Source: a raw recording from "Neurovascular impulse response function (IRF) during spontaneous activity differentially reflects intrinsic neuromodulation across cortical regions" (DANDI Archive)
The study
The authors image the dorsal cortex of awake, head-fixed mice through cranial windows during spontaneous activity, and ask whether the coupling between neuronal activity and haemodynamics depends on neuromodulation.

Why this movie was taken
It is one resting-state recording of many, not chosen for what it shows; no stimulus. Male Thy1-jRGECO1a mouse with implanted cannula; window over one hemisphere, anterior up (may be rotated or mirrored). Left: population neuronal calcium (jRGECO1a). Middle: norepinephrine (GRAB-NE). Right: total haemoglobin (blood volume from reflectance). Same field in all panels; single cells are not resolved. Brighter is more, darker less, relative to each pixel's median over the clip, so constant features are removed. Ranges, black to white: calcium -6.5 to +8.8% dF/F, GRAB -3.1 to +3.4% dF/F, haemoglobin -2.5 to +3.4 uM. 54 s excerpt of a 10 min recording, 181 frames, 0.3 s apart; in the middle and right panels every other frame is interpolated. Fluorescence was corrected for haemoglobin absorption, but vessel artefacts can remain; motion and bleaching were not corrected. Smoothed; no spatial scale. Pupil 40-52% of eye diameter (recording median 50); body movement is intermittent, with the largest 2 s means at 14-16 s and 30-32 s.

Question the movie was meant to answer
How do calcium, norepinephrine and blood volume vary over space and time at rest, and how, if at all, are they related?

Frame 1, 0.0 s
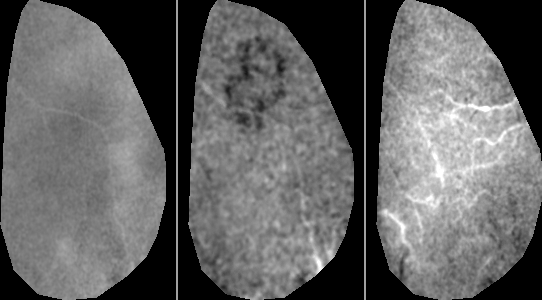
The dorsal cortex here combines three interacting parts: pyramidal neurons, whose pooled calcium jRGECO1a reports; noradrenergic axons from the locus coeruleus, whose release GRAB-NE senses; and a pial and parenchymal vascular bed, whose blood volume total haemoglobin tracks. In other work, local firing dilates arterioles through neuronal, interneuron and astrocyte signals, so blood volume rises about a second or two later. Norepinephrine rises with arousal, alters neuronal excitability and can constrict vessels through adrenergic receptors. The recording tests whether blood volume simply follows neurons or whether this relationship shifts with norepinephrine.

At this moment, neurons sit near their median activity, with only mild elevation in a posterior flank of the window and a small posterior patch. Norepinephrine is also mostly near its median; a clumpy anterior patch reads low, but such a sharp, local texture could reflect uneven sensor or tissue rather than less release. Blood volume is already above median through anterior and central cortex, and branching surface vessels, probably dilated arteries, stand out most. Since calcium is not matched to this pattern, the vessels are probably still responding to activity before the clip, though one frame cannot show that. Thin lines in the fluorescence panels are probably residual vessel artefacts.

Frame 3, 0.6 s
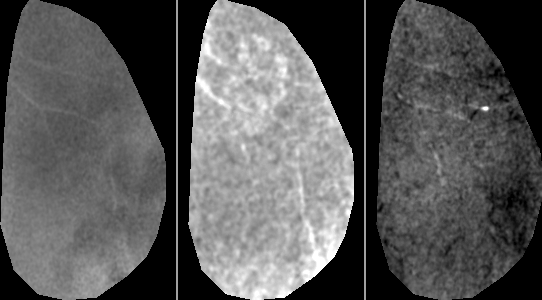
The vascular bed loses blood volume across nearly the whole window, while GRAB-NE rises just as broadly and pooled neuronal calcium falls modestly everywhere except posterior cortex. The bright branching vessels fade into the tissue and the posterior flank drops lowest, as expected if dilated arteries are relaxing back. Falling neuronal drive and noradrenergic constriction could both contribute. But norepinephrine and blood volume change together within 0.6 s, and their intermediate sample is interpolated, so their order cannot be read. This is fast for release in this interval to have caused the constriction; both may belong to an arousal shift already under way. Less haemoglobin absorption, if incompletely corrected, or brain motion could also add to the apparent norepinephrine rise.

The clumpy anterior patch flips from low to high with similar texture, which supports uneven sensor or tissue there over a patch of reduced release. Local calcium patches shift between frames without lasting. One small focus on an anterior-flank vessel stays bright while its parent vessel fades, perhaps blood held locally or an optical artefact.

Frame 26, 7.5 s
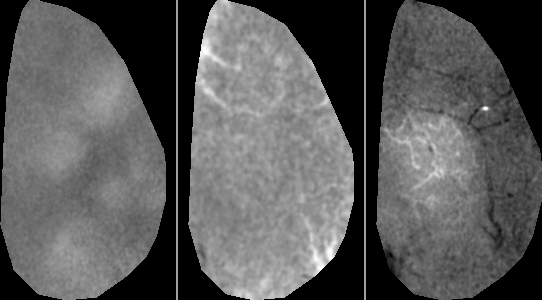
Neurons in the central cortex, toward the window's straight edge, fire a strong focal burst at 6.6 s, about 5% above median while most other regions stay near median, and the vessels over them fill next. By 7.2-7.5 s a branching vessel tree, probably pial arteries, stands above median inside a sharply bounded territory that matches the calcium focus, while vessels on the opposite flank stay below. Calcium there has faded to a weak patch by 7.5 s, so blood trails it by up to about a second, as local dilation predicts. The match is not universal: flank foci at 3.0 and 4.8 s brought no clear local rise. GRAB-NE shows no such bounded patch.

Before this, blood volume and GRAB-NE swung across the window in opposite directions, reversing about every 1.2 s until 5.4 s. This weakens the earlier reading of a single vascular relaxation or arousal shift: such fast mirrored swings probably include residual haemoglobin absorption or brain motion. GRAB-NE swings most in the clumpy anterior patch and along the posterior margin and least over the centre, although blood volume changes about equally there, so the mirror depends on place as well as on blood.

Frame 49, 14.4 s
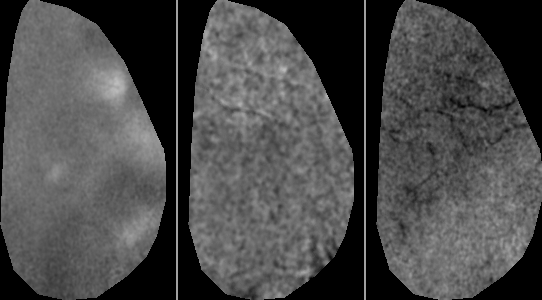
Blood volume moves through the cortex as shifting territories, mostly about a second behind local neurons. The central arterial tree loses its extra filling by 8.4-9.0 s, after calcium there returns to median. Flank neurons are quiet at 8.4-8.7 s and posterior-flank vessels are emptiest at 9.0 s; a neuronal focus forms there at 9.3-10.2 s, and blood volume recovers slowly, by 12.0 s. The clearest case is a strong mid-flank burst at 12.6-12.9 s: by 13.2-13.8 s that flank holds blood while the central bed is depleted. Active central-posterior neurons then lie over empty vessels at 13.2 s, which probably reflects this lag. Anterior and flank neurons fall deeply quiet at 13.5-13.8 s, and by 14.4 s the anterior bed is low, with blood volume near or above median only posteriorly.

GRAB-NE dips at 11.4 s as blood volume peaks, otherwise drifts modestly lower after 8.4 s, and shows no clear surge as movement begins. Its high posterior edge mirrored the low-blood flank, so constriction or residual absorption could explain that pairing. Vessel lines then brightened together in both signals at 12.0 s, so the inverted absorption suggested earlier cannot explain every vessel feature; motion probably contributes.

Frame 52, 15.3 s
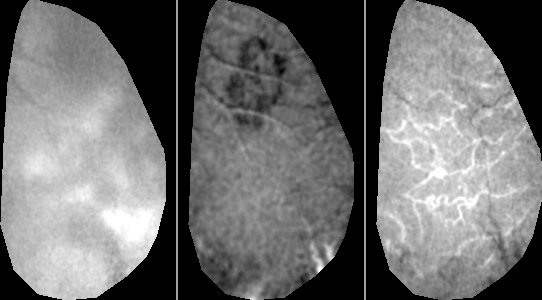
Cortical neurons are recruited broadly as the movement bout develops, and the arterial bed fills almost with them. Calcium rises by 14.7 s, most in central cortex near the straight edge, then spreads posteriorly and reaches about 7% above median in the posterior flank at 15.3 s, while anterior cortex rises least, by 2-3%. Blood volume climbs out of its 14.4 s depletion to about 1 uM above median by 15.0 s. A branching, looping network, probably pial arteries, then stands out across central and posterior cortex. Darker vessels beside it are perhaps veins.

Calcium leads by no more than about 0.6 s, short for a purely neuronal dilation, and the first blood rise at 15.0 s is nearly even across the window although calcium is not. A shared movement- or arousal-linked drive therefore probably adds to local dilation; in other work, fidgeting and whisking drive much of the spontaneous blood signal (PMC8802326). Movement is known only as 2 s means and the 15.3 s blood sample is interpolated, so exact order is uncertain.

GRAB-NE still shows no broad surge. Paired dark and bright vessel edges at 15.0 s indicate brain motion, which, with absorption, may also explain the clumpy anterior patch turning low again, and could mask a modest norepinephrine change.

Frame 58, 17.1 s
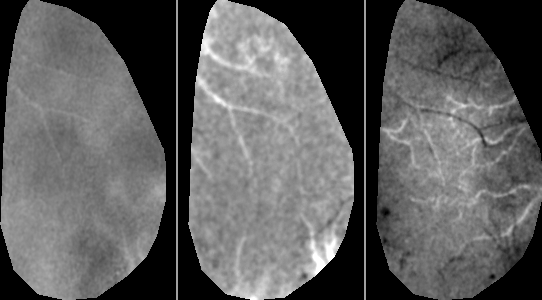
The movement bout recruits neurons across the whole window before the cortex settles. Calcium keeps climbing after 15.3 s to a mean of about 6% above median at 16.2 s, the strongest activation so far, with central and posterior cortex highest and the posterior flank still strongly active; it returns near median by 17.1 s. Blood volume peaks earlier, at 15.6 s, most strongly in central cortex, so filling is less uniform than it looked at first. It is already falling while calcium peaks, and shows no second rise by 17.1 s. The filling peak therefore reflects earlier firing or a movement-linked drive. Central arteries keep some filling over neurons that fired hard, but posterior cortex empties after equally strong firing, so something opposes or cuts short local dilation there.

GRAB-NE climbs from its 15.6 s low to broadly above median. That suits norepinephrine following the bout, since noradrenergic axons track whisking and movement in other work (PMC10238096), and late release could favour constriction. But blood volume falls at the same time, so residual absorption remains a rival, especially as the anterior patch is darkest at peak filling. The large curved vessel, probably a vein, is inverted between these signals, yet its straight branch is bright in both, so neither absorption nor release explains everything.

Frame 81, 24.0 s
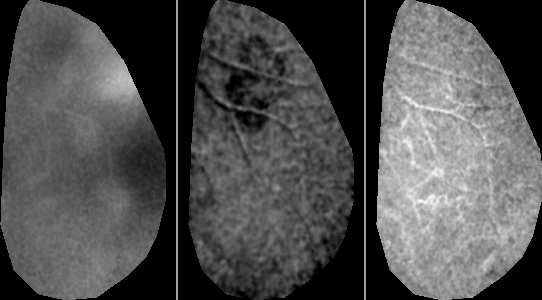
The cortical bed swings between emptying and filling, and within each swing blood tends to lie where neurons fired about a second before. Blood volume is lowest at 18.0 s, deepest in the central tree, refills by 20.4 s, falls window-wide at 21.6 s and stands broadly above median from 23.4 s. Posterior and flank neurons fall silent together at 18.6-18.9 s, and the posterior bed stays empty at 19.2-19.8 s while the centre refills. Strong mid-flank bursts at 21.3 and 22.2 s are followed by filling along the flank and anterior cortex at 22.2-23.4 s, with central arteries left depleted at first. A small posterior-central focus at 21.6 s has no clear match. Flank blood now stands above median over quiet neurons, which may be the tail of those bursts, but the rise at 23.4-24.0 s reaches every region, so a shared movement- or arousal-linked drive probably adds.

GRAB-NE mirrors blood volume: low at 20.4 s, high at 21.6 s, low now. Falling norepinephrine could release constriction, but the large curved vessel has reversed in both signals and its straight branch is now inverted too, favouring residual absorption. Paired edges add motion. The anterior patch follows the same reversals, so the late noradrenergic rise suggested at 17.1 s is less secure. Swings this fast may also be partly missed between samples.

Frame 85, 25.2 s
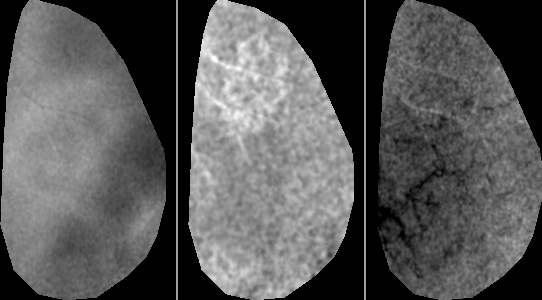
The arterial bed empties from the broad filling at 24.0 s to near median by 24.6 s. By 25.2 s it is well below median, most deeply in the central tree and the vessels behind it along the straight edge. The large curved vessel stays slightly above median, which fits a vein draining later than arteries constrict. Central neurons were quiet at 24.3-24.9 s, while the flank fired strongly at 24.3 s and more weakly at 24.6 s, and now keeps more blood than the centre. That pattern fits blood volume trailing local activity by about a second. Central neurons are active again at 25.2 s over the depleted tree, as such a lag allows.

GRAB-NE climbs broadly as blood leaves, so noradrenergic constriction is plausible, but simultaneous change does not establish it. The depleted central tree has no bright counterpart in GRAB-NE, and the rise is strongest anteriorly. This same uneven pattern has accompanied the earlier swings, so spatially uneven sensor or absorption correction explains it more simply than regional release. The anterior patch's flip fits that reading. The curved vessel is bright in both signals, so absorption is not the whole account.

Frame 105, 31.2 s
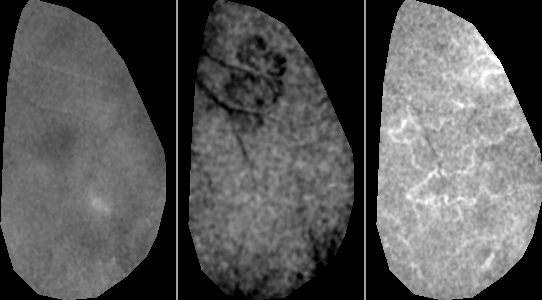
Local neuronal activity appears to drive one flank of the arterial bed before the whole bed fills. Neurons in the anterior flank form a focus at 28.2 s and fire again at 29.4-29.7 s, while central and posterior-flank neurons fall silent by 29.7-30.0 s. By 30.6 s blood volume is well above median in that same anterior territory and the centre stays empty, the clearest local match so far, with a lag near a second. Mid-flank bursts at 27.3 and 28.5 s bring smaller responses: the flank holds only slightly more blood than the centre at 28.2 and 29.4 s.

Central neurons are active at 30.3 s over a depleted bed. By 31.2 s, as the second movement bout builds, the central arterial tree fills strongly. Local dilation fits, but vessels fill across the window, including where calcium is near median, suggesting an added arousal or systemic drive. The straight branch stays low, so it is probably a vein.

GRAB-NE loses its 25.2 s rise by about 26 s, probably quick for clearance and sensor unbinding, which weakens the earlier constriction reading. It falls again during filling, mainly anteriorly and posteriorly, where residual absorption may contribute, but not at the brightest arteries. The straight branch is low in both signals, suggesting motion too.

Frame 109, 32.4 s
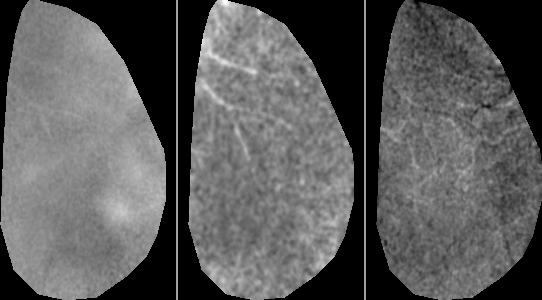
Neurons fire a broad burst after the arterial bed has already filled, and blood volume falls during it, much as around the calcium peak of the first bout. Calcium rises in the anterior flank and centre at 31.5 s, becomes window-wide by 31.8-32.1 s with foci in the anterior flank, centre and posterior flank edge, and is still about 2% above median at 32.4 s, brightest in the mid-flank. The 31.2 s filling therefore came too early to be driven by this burst; earlier central activity and an arousal or systemic drive remain candidates. The central tree keeps some blood while anterior and flank cortex drop below median, including under active anterior-flank neurons, whose dilation may still be pending. A vessel there is sharply depleted beside a brighter one, perhaps a vein.

GRAB-NE is lower at 31.8 s, then rises anteriorly and along the flank as blood leaves. Noradrenergic constriction or residual absorption could each explain this complementary pattern. The straight branch brightens in both signals by 31.8 s, so its earlier low reading is weak evidence for a vein and more probably reflects motion.

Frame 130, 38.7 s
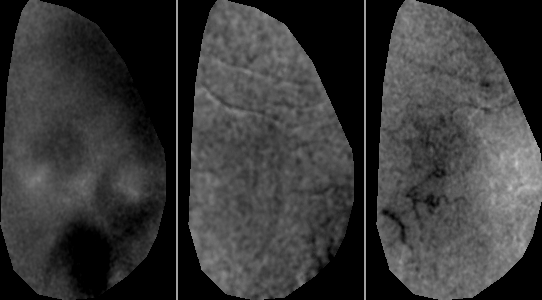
Blood volume now divides the cortex into territories that largely follow where neurons fired about a second before. An anterior-flank focus at 33.9 s is followed by filling there at 34.2-34.8 s. A posterior-central neuronal focus at 34.5 s, surrounded by silent flank and anterior neurons, is followed at 35.4 s by filling of the vessels over it. A flank burst lasting from 37.2 to 38.4 s, with central neurons quiet at 37.8 s, gives way to a filled flank and depleted central arteries from 38.4 s, although calcium has now dropped across most of the cortex. This supports local dilation, but the current blood sample is interpolated, so the lag is approximate. Coupling is still incomplete: a mid-flank focus at 33.6 s adds little blood there, and repeated synchronous silence of posterior neurons, probably withdrawn excitatory drive, brings no clear emptying.

Broad filling at 36.6 s, with calcium raised across the window at the same time, and emptying by 37.8 s suggest an added global drive. GRAB-NE mirrors that swing, so constriction or absorption could contribute, while paired vessel edges at 37.8 s indicate motion. GRAB-NE now lacks a matching flank-centre division, so norepinephrine alone does not explain it.

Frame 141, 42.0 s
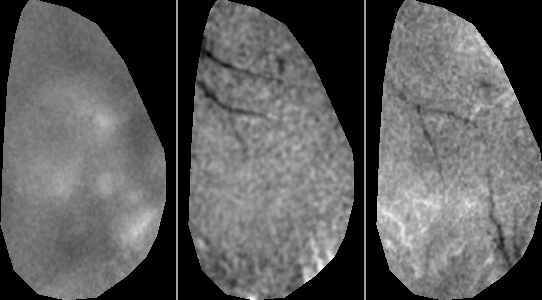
Neurons now seem to set blood volume in both directions, and losses develop more slowly than gains. Neurons along the anterior flank are active at 39.3 and 39.9 s, with silence between, and the anterior arteries fill, highest near 40.2-40.8 s. A brief central focus at 39.3 s precedes partial recovery of the depleted centre at 40.2 s. Central neurons then fall quiet, within a window-wide drop that is deepest at 40.8 s, and the anterior part of that bed is empty again at 40.8-41.4 s. The flank, silent from 38.7 s, loses its excess blood over about two seconds. This weakens the earlier view that neuronal silence brings no emptying: withdrawn drive probably lets arterioles regain tone. Posterior vessels near the straight edge fill from 40.8 s without an equally clear preceding focus, so coupling remains incomplete.

GRAB-NE is low across the window at 39.0-40.8 s, darkest in the clumpy anterior patch and posterior flank, and returns near median by 42.0 s as anterior blood declines. Residual absorption acting through uneven sensor or tissue fits the patch. GRAB-NE is low over the filled anterior flank and the empty centre alike, so noradrenergic constriction is unlikely to explain the central emptying. By 42.0 s, vessel lines reverse in both signals, indicating motion.

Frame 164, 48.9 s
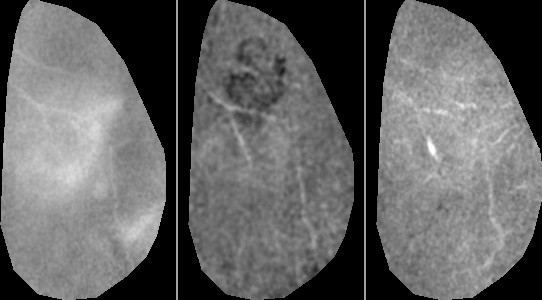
Neurons along the flank fire, and the arterial bed over them fills about a second later before blood spreads more widely. The flank is almost silent at 44.4 s, then its neurons form a band from 45.6 s that peaks at 46.2 s, near 7% above median. Mid-flank vessels are full by 46.8 s and the anterior-flank arteries stand out by 47.4-47.7 s. This fits local dilation. The posterior flank edge stays comparatively empty; its own neurons were active only briefly, at 46.2-46.5 s. Silence at 44.4 s also brings little flank emptying at 45.6 s. Central neurons become broadly active at 48.9 s, when filling has already held for more than a second, so that burst did not cause it.

GRAB-NE falls across the window at peak filling, to its lowest so far at 47.4-48.0 s, and partly recovers by 48.6 s, compatible with release of constriction or residual absorption. The anterior patch darkens far more than blood there explains, as uneven sensor or tissue would predict.

A bright focus on the straight branch, faint earlier, persists from 45.6 s and lengthens, perhaps through local blood accumulation or an optical artefact.

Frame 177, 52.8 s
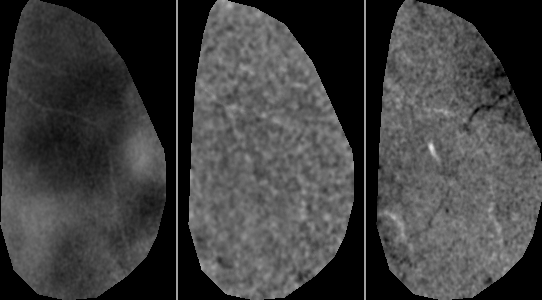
Neurons fire in central cortex, about 6% above median at 49.2 s, and local dilation probably holds blood there while posterior vessels empty, before a wider drive overrides that division. The activity becomes a diagonal band reaching the anterior flank at 49.5 s. Central vessels stay near or above median through 50.4 s as the rest of the window drains. Yet by 51.0 s this bed is below median too, so the response to that strong firing is brief. A separate strong mid-flank burst at 50.4-50.7 s is followed at 51.6 s by filling that is greatest in that flank, about 2 uM above median, but reaches every region, so local dilation adds to a global rise that coincides with renewed body movement. The anterior flank is depleted at 52.8 s after only mild quiet there at 51.0-51.3 s, a weaker match. Central and anterior neurons are now nearly silent, but any vascular response would come later.

GRAB-NE peaks as blood drops, but is lowest at 52.2 s, after the filling peak. Instantaneous absorption alone does not predict that delay; falling norepinephrine or sensor kinetics may contribute, though paired dark vessels at 51.6 s indicate motion.

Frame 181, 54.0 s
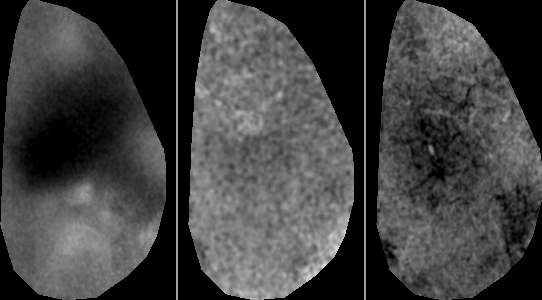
Neurons fall silent across most of the cortex, and the vascular bed empties with them, most where silence is longest. Calcium drops window-wide at 52.8 s, partly recovers at 53.1 s, and drops again at 53.4 s, when posterior cortex is briefly the quietest. Blood volume is below median everywhere by 53.4 s, most deeply in the central arterial tree, whose neurons stayed below median throughout; withdrawn dilation is a likely cause. The posterior flank empties after its own quiet at 52.8-53.4 s, while the mid-flank, whose neurons fired at 53.1 s, loses less. The deeper silence now spanning central cortex to the anterior flank came too late to start this emptying. The anterior flank regains a little blood after only weak activity, so coupling remains incomplete, and the window-wide fall suggests a shared component as well.

GRAB-NE returns near median by 53.4 s, most visibly in the clumpy anterior patch and along the posterior flank edge, where constriction or residual absorption could contribute. It shows little change over the depleted central tree, so neither explains that emptying well. Across the clip, blood territories repeatedly follow neurons by about a second on top of window-wide swings, and norepinephrine's role remains unresolved.

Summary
Cortical neurons fire in shifting patches, and nearby vessels fill about 0.9-1.2 s later, while a broader drive fills or empties the whole arterial bed every few seconds. Norepinephrine could add constriction, but its contribution cannot be isolated here.

Early on (0-5.4 s), blood volume and GRAB-NE swung broadly in opposite directions. A central burst at 6.6 s was then followed by a sharply bounded central filling at 7.2-7.5 s. As the first movement bout developed, calcium and blood volume rose within about 0.6 s of each other (14.7-15.0 s); blood peaked at 15.6 s, but calcium peaked window-wide at 16.2 s, about 6% above median, while blood volume was already falling. In the second bout, filling at 31.2 s likewise came before a broad burst at 31.5-32.4 s.

Local coupling recurs through the clip: flank bursts at 12.6, 21.3, 37.2-38.4, 46.2 and 50.4 s and anterior-flank firing at 29.4-29.7 s each preceded filling of the same territory. Posterior silence at 18.6-18.9 s and central quiet at 52.8 s preceded emptying.

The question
The movie answers the question partly. Calcium varies as local foci, broad bursts and regional silences. Blood volume combines two components. Once the window average is removed, its map resembles the calcium map of 0.9-1.2 s before (mean spatial correlation about 0.3, about 0.5 when calcium patches are strongest), with failures such as 3.0 s. The window average behaves differently: blood rises with calcium at nearly zero lag (correlation 0.47), and is low about 1.8 s after calcium is high. It is higher during 2 s periods with more whisking (about 0.7) and lower two seconds later, so the global part is probably movement- or arousal-linked; in other work such movements drive much of the spontaneous blood signal (PMC8802326).

GRAB-NE is mostly broad and often opposes blood volume (20.4-25.2, 46.5-48.9 s). It shows no surge at movement onset but tends to be higher about two seconds after movement, when blood is low, which fits delayed release and constriction. This is not secure. The opposition to blood is strong in the clumpy patch and margins and weak or absent centrally, a nearly identical map in a second recording of this mouse, and a sensor that cannot respond to norepinephrine also shows place-dependent links to blood and a rise around movement. Residual absorption and motion therefore remain rivals, and bleaching may explain the slow decline of GRAB-NE. Central emptying at 41.4 and 54.0 s has no matching GRAB-NE rise. Whether norepinephrine changes the coupling is not resolved. Interpolated samples limit lag estimates.

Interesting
1. Neurons fall silent together across large territories (posterior cortex and flank at 18.6 s, most of the window at 53.4 s, centre to anterior flank at 54.0 s), sometimes recovering within 0.3 s. These may be regional down states during quiet wakefulness. I am confident of the calcium drops and unsure of their cause. Local field potential and unit recordings during imaging would test it.

2. Local and global blood volume obey different timing: territories trail neurons by about a second, but the whole-window level rises with or before the calcium peak in both movement bouts (15.6 and 31.2 s). Arousal-linked or systemic dilation could supply the fast part, but earlier firing could too. I am fairly confident of the local lag and less so of the global cause, with two large bouts. Aligning many bouts to finely timed movement, with blood pressure recorded and cholinergic or adrenergic receptors blocked locally, would separate these.

3. Blood volume reverses across the window within about 1-2 s (0-5, 20.4-21.6 s), and most of its global power lies at 0.2-0.4 Hz. Repeated small movements could pace it; undersampled breathing or heart pulsation, or brain motion, could add. I am moderately sure that local neurons are not the sole cause. Faster imaging with respiration, heart and motion recordings would test it.

